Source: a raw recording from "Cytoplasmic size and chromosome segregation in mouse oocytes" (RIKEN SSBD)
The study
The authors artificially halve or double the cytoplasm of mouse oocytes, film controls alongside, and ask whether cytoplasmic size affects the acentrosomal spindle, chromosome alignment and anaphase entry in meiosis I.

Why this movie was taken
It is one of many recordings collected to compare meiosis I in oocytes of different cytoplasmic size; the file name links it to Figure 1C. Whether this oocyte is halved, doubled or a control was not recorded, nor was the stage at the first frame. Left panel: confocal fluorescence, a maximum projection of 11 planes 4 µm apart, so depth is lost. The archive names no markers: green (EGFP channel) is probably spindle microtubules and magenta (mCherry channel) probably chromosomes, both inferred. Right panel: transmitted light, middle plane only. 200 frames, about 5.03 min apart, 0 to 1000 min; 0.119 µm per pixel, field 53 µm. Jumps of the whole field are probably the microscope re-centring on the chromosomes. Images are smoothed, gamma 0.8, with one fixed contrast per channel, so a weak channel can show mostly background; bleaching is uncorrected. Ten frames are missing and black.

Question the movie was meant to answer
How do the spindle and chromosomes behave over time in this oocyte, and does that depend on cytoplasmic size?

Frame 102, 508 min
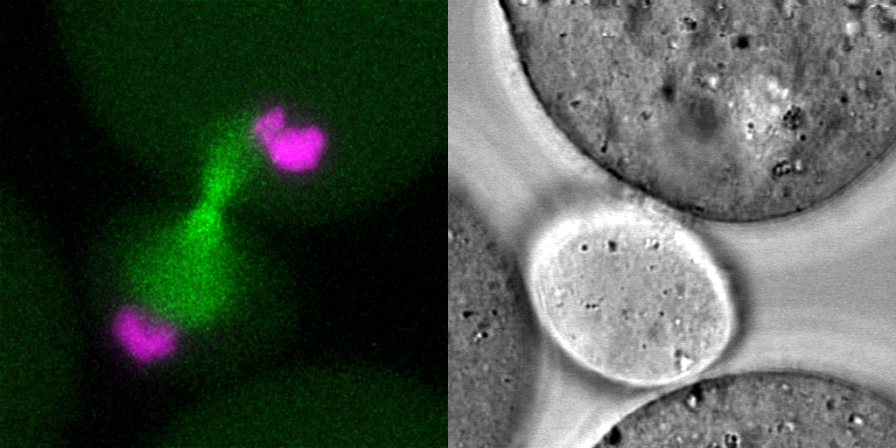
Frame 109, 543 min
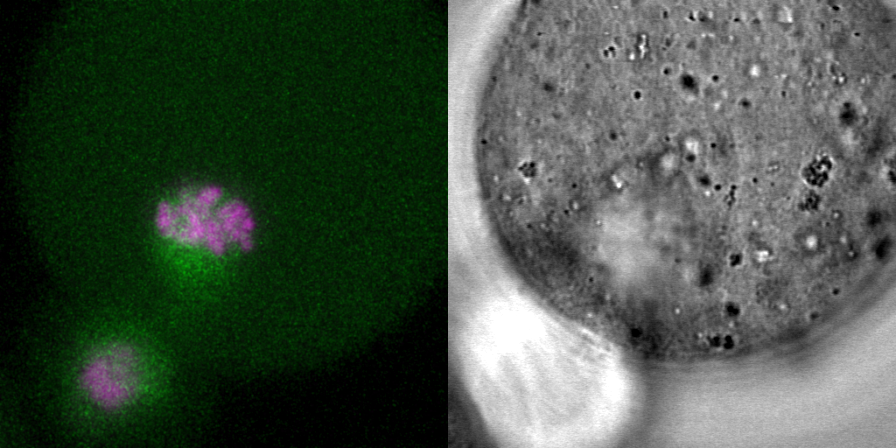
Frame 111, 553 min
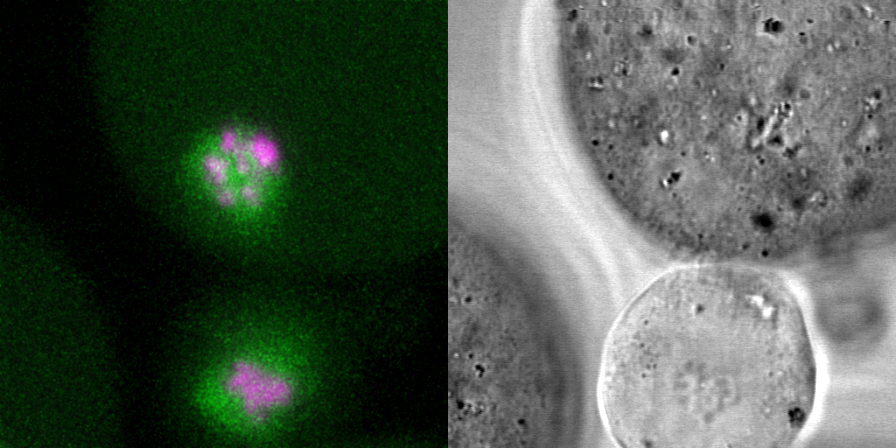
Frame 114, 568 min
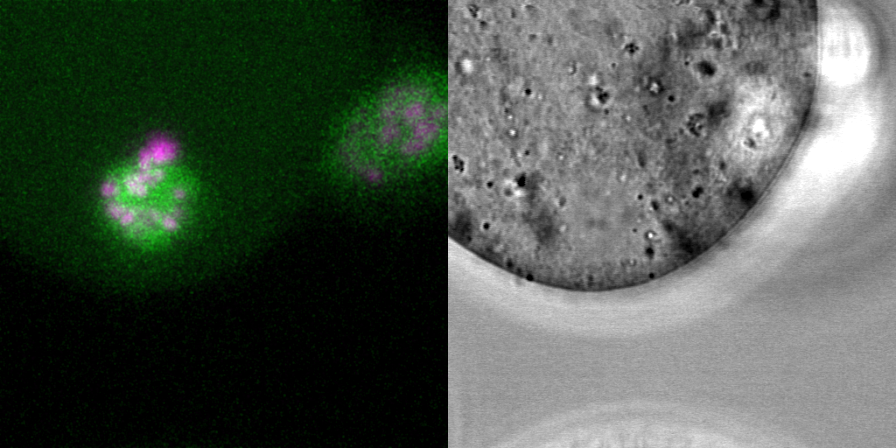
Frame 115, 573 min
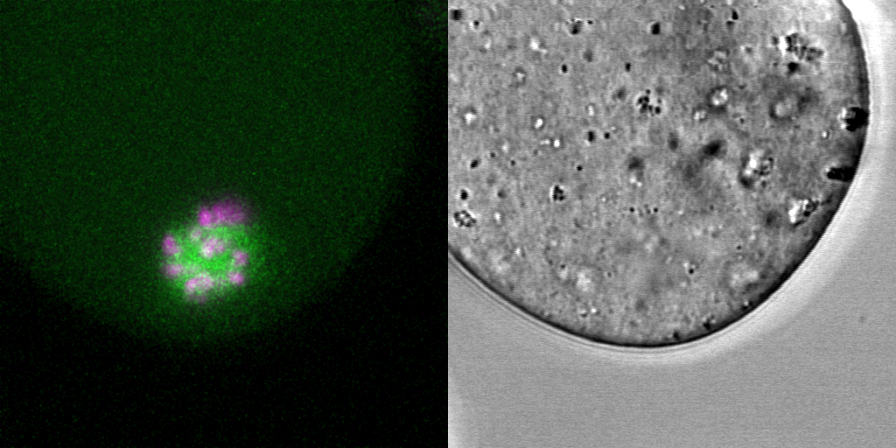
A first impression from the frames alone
The polar body and new spindle lose alignment within about 25 min, which a rigid roll cannot explain. At 543 min the oocyte's chromosomes lay almost on the line from oocyte centre to polar body, as expected for telophase partners. By my rough contact-sheet estimate the projected angle between them was about 20-25 degrees at 553 min and about 75 degrees at 568 min, with the chromosomes still some 16 µm off the estimated centre. A radial line stays radial in any projection, so rolling of the pair alone, as notes 11-12 suggested, should not open this angle. Either the polar body slid over the oocyte surface or the chromosomes moved inside the oocyte. This followed loss of the detectable midzone thread, so it fits release of a mechanical tether and is indirect evidence about abscission. Polar body displacement is known in handled oocytes; here it would be timed to meiosis II ball assembly.

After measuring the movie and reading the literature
Polar body wanders after its tether fades
In two of three mouse eggs that could be tested, the small polar body drifted out of line with the egg's own chromosomes as the microtubule strand joining them faded; in the third the strand also vanished but the two stayed roughly in line.

What could not be tested comes first. The movies are maximum projections, so the 3D angle between polar body and oocyte chromosomes was not measured; granule tracking failed in this movie after frame 107; and no membrane marker shows abscission. One of three testable oocytes goes against a simple tether-release account.

When a mouse oocyte finishes meiosis I, its polar body and the chromosomes it keeps stay joined by a narrowing midzone bundle. The reader saw the two move out of line, and in projection that is real: -22 deg at frame 108, -2, +10, +25, +32, +45 and about +74 at frame 114, with uncertainties of a few degrees. But the pair was not radial beforehand. It sat 24-32 deg off on the other side at 101-107, and 543 min is a zero crossing. A radial line stays radial in projection, but this pair was oblique, so a rigid pair 30 deg apart that rolls with the oocyte reproduces frames 104-113. At 107-109 the change comes almost wholly from the chromosomes' projected position, when tilt is large. Projection therefore probably produced part of the effect. True relative displacement here rests on frame 114 and the missing polar body at 115-116.

L13 is a better case, being nearly in-plane. After straightening from about 24 deg off at frame 120, the pair lay within about 6 deg at 123-133. With the thread gone at 136 they were 18 deg apart, and about 69 deg at 149, 67 min later, with some reversals and weaker fits between. The oocyte chromosomes stayed at 88-99 deg. In the two steps that granules could resolve (143-145), the oocyte turned by about 2 deg or less per step while the polar body moved 12 deg. So there the polar body moved over a still oocyte.

In 2 of 3 testable oocytes the shift came as the thread faded. In L34 the thread vanished and the line between the masses turned about 15 deg or less in about 45 min. Loss of the link may permit wandering but does not by itself produce it; a push is probably also needed (inference).

This is a new case of a known kind. The nearest paper opened, PMC3353562, reports spindle and polar body moving relative to each other in thawed human oocytes; PMC7760350 describes midbody tethering in invertebrates, and PMC10654508 midbody remnants in mouse. What is left is a live time course in two mouse oocytes, without visible zonae, with one counter-example. The source abstract does not mention it; the full paper was not available.

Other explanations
1. Whole-oocyte roll with the pair fixed at an oblique 30 deg: fits main frames 104-113, strained by 114 and by the absent polar body at 115-116. In L13 relative motion is clear because both lie near the image plane. About 15% as the whole story in the main movie; very likely contributes at 106-109.
2. Chromosomes move inside a still oocyte: in L13 at 143-145 not so. In the main movie it cannot be dismissed, since chromosomes account for most of the projected change at 107-109; offset rising from 8 µm (108) to 17 µm (115) could be tilt or re-centring. About 15%.
3. An outside push as driver, whatever the tether does: neighbours are close at 110-113 in the main movie; none is visible around L13, but there the polar body elongates and divides its chromosomes while moving. Compatible with the best explanation as the force.
4. Imaging jump or fit error: unlikely; angles are relative to the oocyte centre with intervals of a few degrees. Maximum projection, however, can inflate and flip the angle, and probably did so around 107-110.

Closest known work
Nearest: PMC3353562 (opened, passages): human frozen-thawed MII oocytes; 94 of 177 had the spindle in a new place relative to the polar body, and the authors conclude that spindle and polar body move relative to each other. Same: relative displacement. Differs: human, after freezing and spindle regrowth, before/after images. Left as new: a live time course in two mouse oocytes beside fading of the midzone thread, with one counter-example.
PMC7760350 (opened, passages): in ascidians and other invertebrates PB1 stays tethered to the egg through PB2 via the midbody remnant. Same: a midbody link anchors polar-body position. Differs: invertebrates, tether persists.
PMC10654508 (opened, passages): mouse meiotic midbody and remnant; abscission suggested after late telophase I. Same stage. Differs: passages read do not measure polar-body angle or movement.
PMC8448345 (opened, one passage): MII spindle actively held off-centre and parallel to the cortex. Not about PB1 displacement.
PMC3179692 (search abstract only): polar body extrusion mechanics.

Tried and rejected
Granule registration in the main movie: no usable peak after frame 107 (best NCC 0.11-0.16; a synthetic 25 deg control was recovered). In L13 most steps during the movement were also unclear (133-143 and 145-146: best rotations -26, -10, -4, -40, +20, -14; 146-147: 0, NCC 0.16 against 0.12); only 143-145 was clear.
Strict exclusion of a rigid roll from 109-113: rejected.
'Always aligned while tethered': rejected. Main pair was 24-32 deg off; L13 frame 120, tethered, was about 24 deg off on the other side before straightening by 123.
L13 fits at 139-149 are weaker (R 30.5-35.5 against about 29.5 µm), so single angles there are less certain and not monotonic.
L34: negative; line angle 103 (138), 100 (139), 93-98 (142-146), 88 (148), then the field follows the polar body; no oocyte-centre fit was made. L40: not testable. Free-radius fit at 114 not trusted.

